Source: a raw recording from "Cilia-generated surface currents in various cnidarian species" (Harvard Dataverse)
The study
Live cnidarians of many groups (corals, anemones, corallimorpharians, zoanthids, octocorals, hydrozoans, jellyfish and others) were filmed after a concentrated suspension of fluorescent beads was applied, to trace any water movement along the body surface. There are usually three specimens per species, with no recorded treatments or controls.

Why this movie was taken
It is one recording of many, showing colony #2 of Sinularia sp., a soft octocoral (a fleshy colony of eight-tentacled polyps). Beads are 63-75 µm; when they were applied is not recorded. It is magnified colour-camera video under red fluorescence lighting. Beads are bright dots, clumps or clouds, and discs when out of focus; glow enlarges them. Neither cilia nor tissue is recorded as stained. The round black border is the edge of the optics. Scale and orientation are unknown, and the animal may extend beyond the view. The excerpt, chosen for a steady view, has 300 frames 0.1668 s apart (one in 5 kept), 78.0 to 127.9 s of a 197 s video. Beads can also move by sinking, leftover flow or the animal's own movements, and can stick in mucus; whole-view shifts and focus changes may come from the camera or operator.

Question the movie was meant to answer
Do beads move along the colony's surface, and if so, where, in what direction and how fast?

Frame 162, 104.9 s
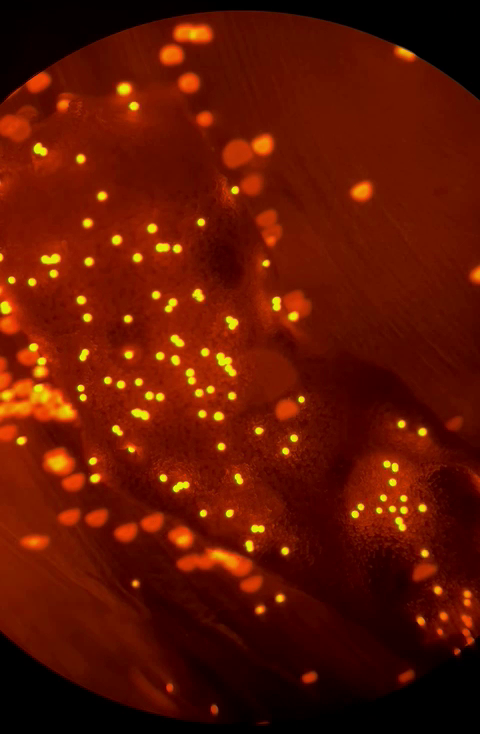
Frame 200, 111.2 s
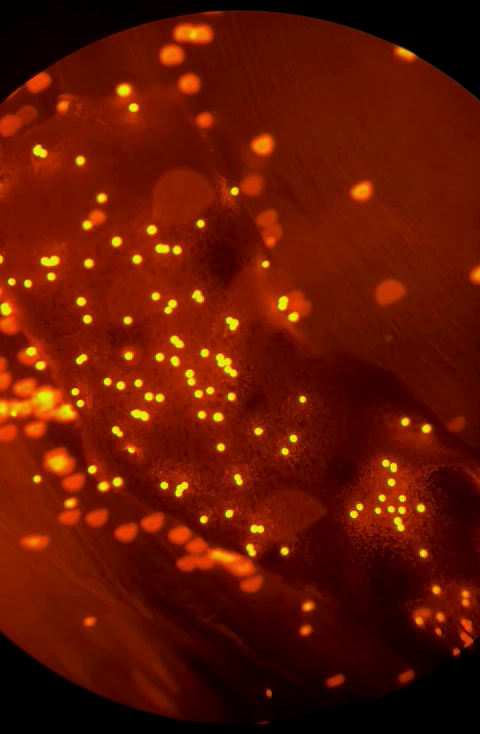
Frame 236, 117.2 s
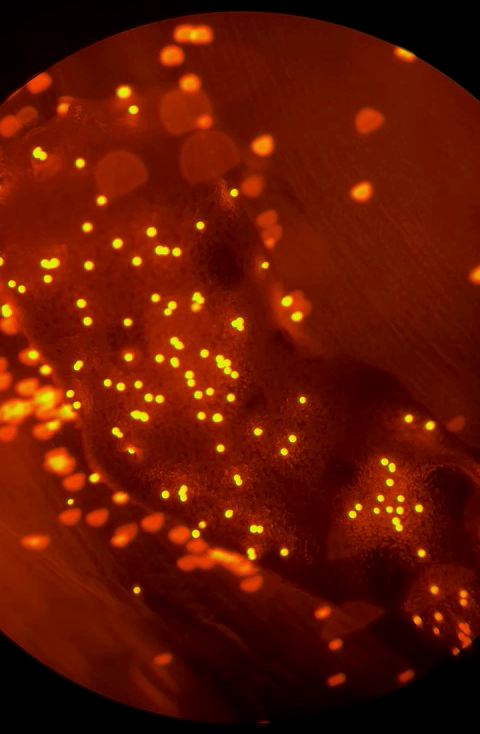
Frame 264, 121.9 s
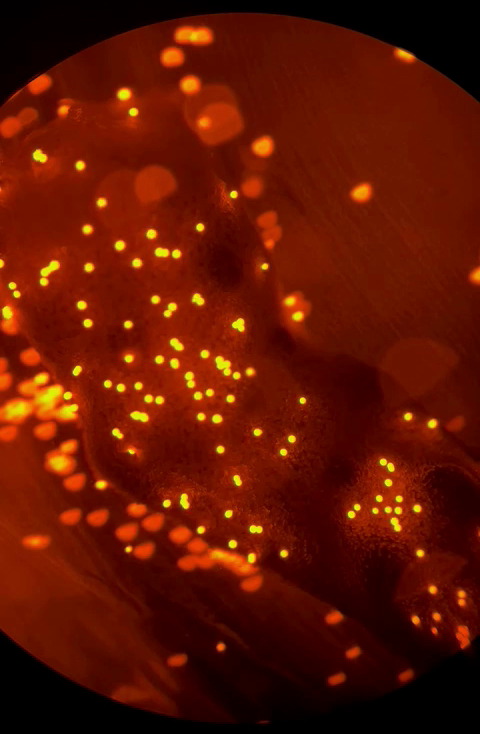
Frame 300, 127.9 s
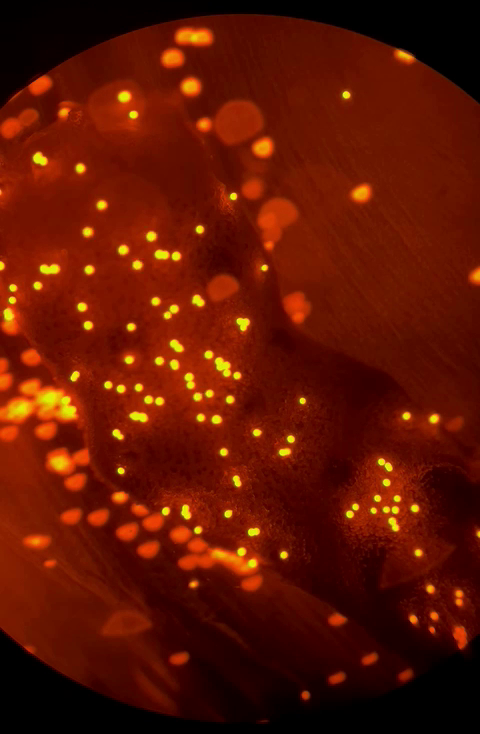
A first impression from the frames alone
Tissue abruptly gives up a bead held in a pit for 45 s. Seen: a bead lighting the tissue around it holds its place from 78.0 s to at least 122.1 s. By 123.6 s it sits about one diameter or more away and a dark pit is exposed. It then only creeps. The jump is far faster than the colony's slow shortening and no neighbouring bead jumps. Inference: the pit could be a retracted polyp's opening, with the bead expelled by the polyp, squeezed out by shortening tissue or freed by giving mucus. A passing current is less likely because exposed neighbours did not move.

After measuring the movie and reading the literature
Soft coral pit lets go of a bead
One bead lodged in a tiny pit on a slowly shrinking soft coral became partly hidden over about 45 seconds, then slipped out in about a second and left a dark hole, while beads stuck to the nearby skin did not jump; what pushed it out is not known.

What cannot be tested comes first: the excerpt keeps one frame in five, from a single viewpoint, so a fast movement of the pit's rim, the pit's depth and its identity as a polyp opening are all out of reach. This is one release of one bead, in 1 of 3 colonies.

The event itself is real. From 78.0 to 123.0 s the bead moved only 3.7 px, drifting with the tissue. From frame 272 it moved 15 px, about two bead diameters, in about 1.3 s, peaking at 3.8 px per frame and slowing to a creep. A dark pit remained and did not close.

Tracking adds a detail. Before release the bead was gradually hidden: its visible area shrank by over a quarter and its outline flattened from 0.93 to 0.68, then was round again within two frames. One of 56 held beads here did this, none of 40 and 58 in the other colonies, by a filter tuned on this bead. A lower lip seems to cover it in the enlarged frames, but an edge profile narrows on both sides, so the covering side is not proven and tilt or sinking may contribute.

Meanwhile the colony was shortening. All 8 stuck beads measured above and beside the pit drew nearer to it, by 1.2-3.9 px. That favours a slow pinch. But shortening did not quicken before release, and no local twitch was resolved. A pinch alone also cannot carry a microscopic bead two diameters, because motion stops when the force stops; slope, a little outflow or mucus recoil must have helped. Peak speed, about 0.2 mm/s, is too close to the settling speed, with too uncertain a scale and frame rate, to decide.

A current or collision is unlikely. The three long-tracked in-focus drifting beads present at release moved right, the target left, though a blurred bead higher up moved up-left, so flow was not uniform. Some loose flank beads crept and one made a 0.83 px step around the time of release. Surface cilia are an unlikely cause, since the source paper reports none extending in Sinularia.

So a passive squeeze-out is the best guess, not a finding. Active ejection by a polyp is possible but unshown: the pit is far smaller than colony 3's lobed openings, and beads lying in one of those stayed put. The nearest paper opened lists contraction, mucus and gravity as ways corals shed particles; what is new is only the fine timing in one soft coral. Unskipped frames near 123 s, or repeats with a muscle relaxant, would decide.

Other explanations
1. Active expulsion through a polyp pore, about 17%. For: motion decaying over about 2 diameters; pit left open. Against: no tentacles or resolved rim movement; pit far smaller than the lobed openings in colony 3; 1 event in 3 colonies.
2. Mucus hold giving way, about 16%. For: sudden release, recoil-like decay, faint specks near the bead late on. Against: does not by itself predict the gradual hiding; mucus is not visible.
3. Gravity alone as the lip sags or the surface tilts, about 9%. For: release and later creep share a direction; flank beads creep. Against: hiding grew right up to release.
4. Passing current or striking bead, about 2%. Against: drifting in-focus beads moved right (14 of 14 long tracks after frame 150; 3 of 3 of those present at release), the target left; no large moving object appeared in the 18-35 px ring, frames 262-277. For: flow is not uniform, since a defocused disc high above, about 50 px or more away, moved up-left, and one drifter (4.6 px/frame) was faster than the target's peak.
5. Shadow or imaging artefact, under 1%: bead tracked in every frame, global brightness steady. Part of the slow dimming could still be tilt or depth rather than a lip.

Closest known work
Nearest: PMC8795188 (opened), Stylophora pistillata with sediment and microplastics. It cites active rejection by contraction, stomodeal distention, hydrostatic inflation and mucus, and describes gravity fall-off. Same: particles shed by tissue action or gravity. Differs: stony coral, hourly scoring. Left as new: only a time-resolved single-bead hold, partial hiding and release in one soft coral.
PMC13111671 (opened): source paper; no surface flow in Sinularia; no pit release in passages read.
PMC9473484 (opened): sponges shed waste from inlet pores by slow contractions. Differs: other phylum, mucus clumps, cycles of hours.
PMC8010021 (opened): octocoral Corallium rubrum ingests microplastics and traps them in mucus; no timed release in passages read.
PMC4486433 (abstract only): anthozoan polyp retraction muscles; background only.

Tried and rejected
Bead collision: no striking object found. Sudden colony twitch: stuck beads and masked flow show none. Brightness or focus change: global brightness steady, 46 other beads lose less area. Pit snapping shut: it did not; earlier apparent widening was partly the bead mask, and a fixed mask gives 70-85 px with no clean trend. Lower lip as the proven cover: withdrawn to "suggested", because the edge profile is two-sided. Jumps elsewhere: identity swaps or a defocused bead. Projection and excerpting: a single view cannot separate covering from tilt or sinking, and the one-in-5 frames could hide a fast rim movement; neither would create the 15 px jump, which spans several consecutive frames.

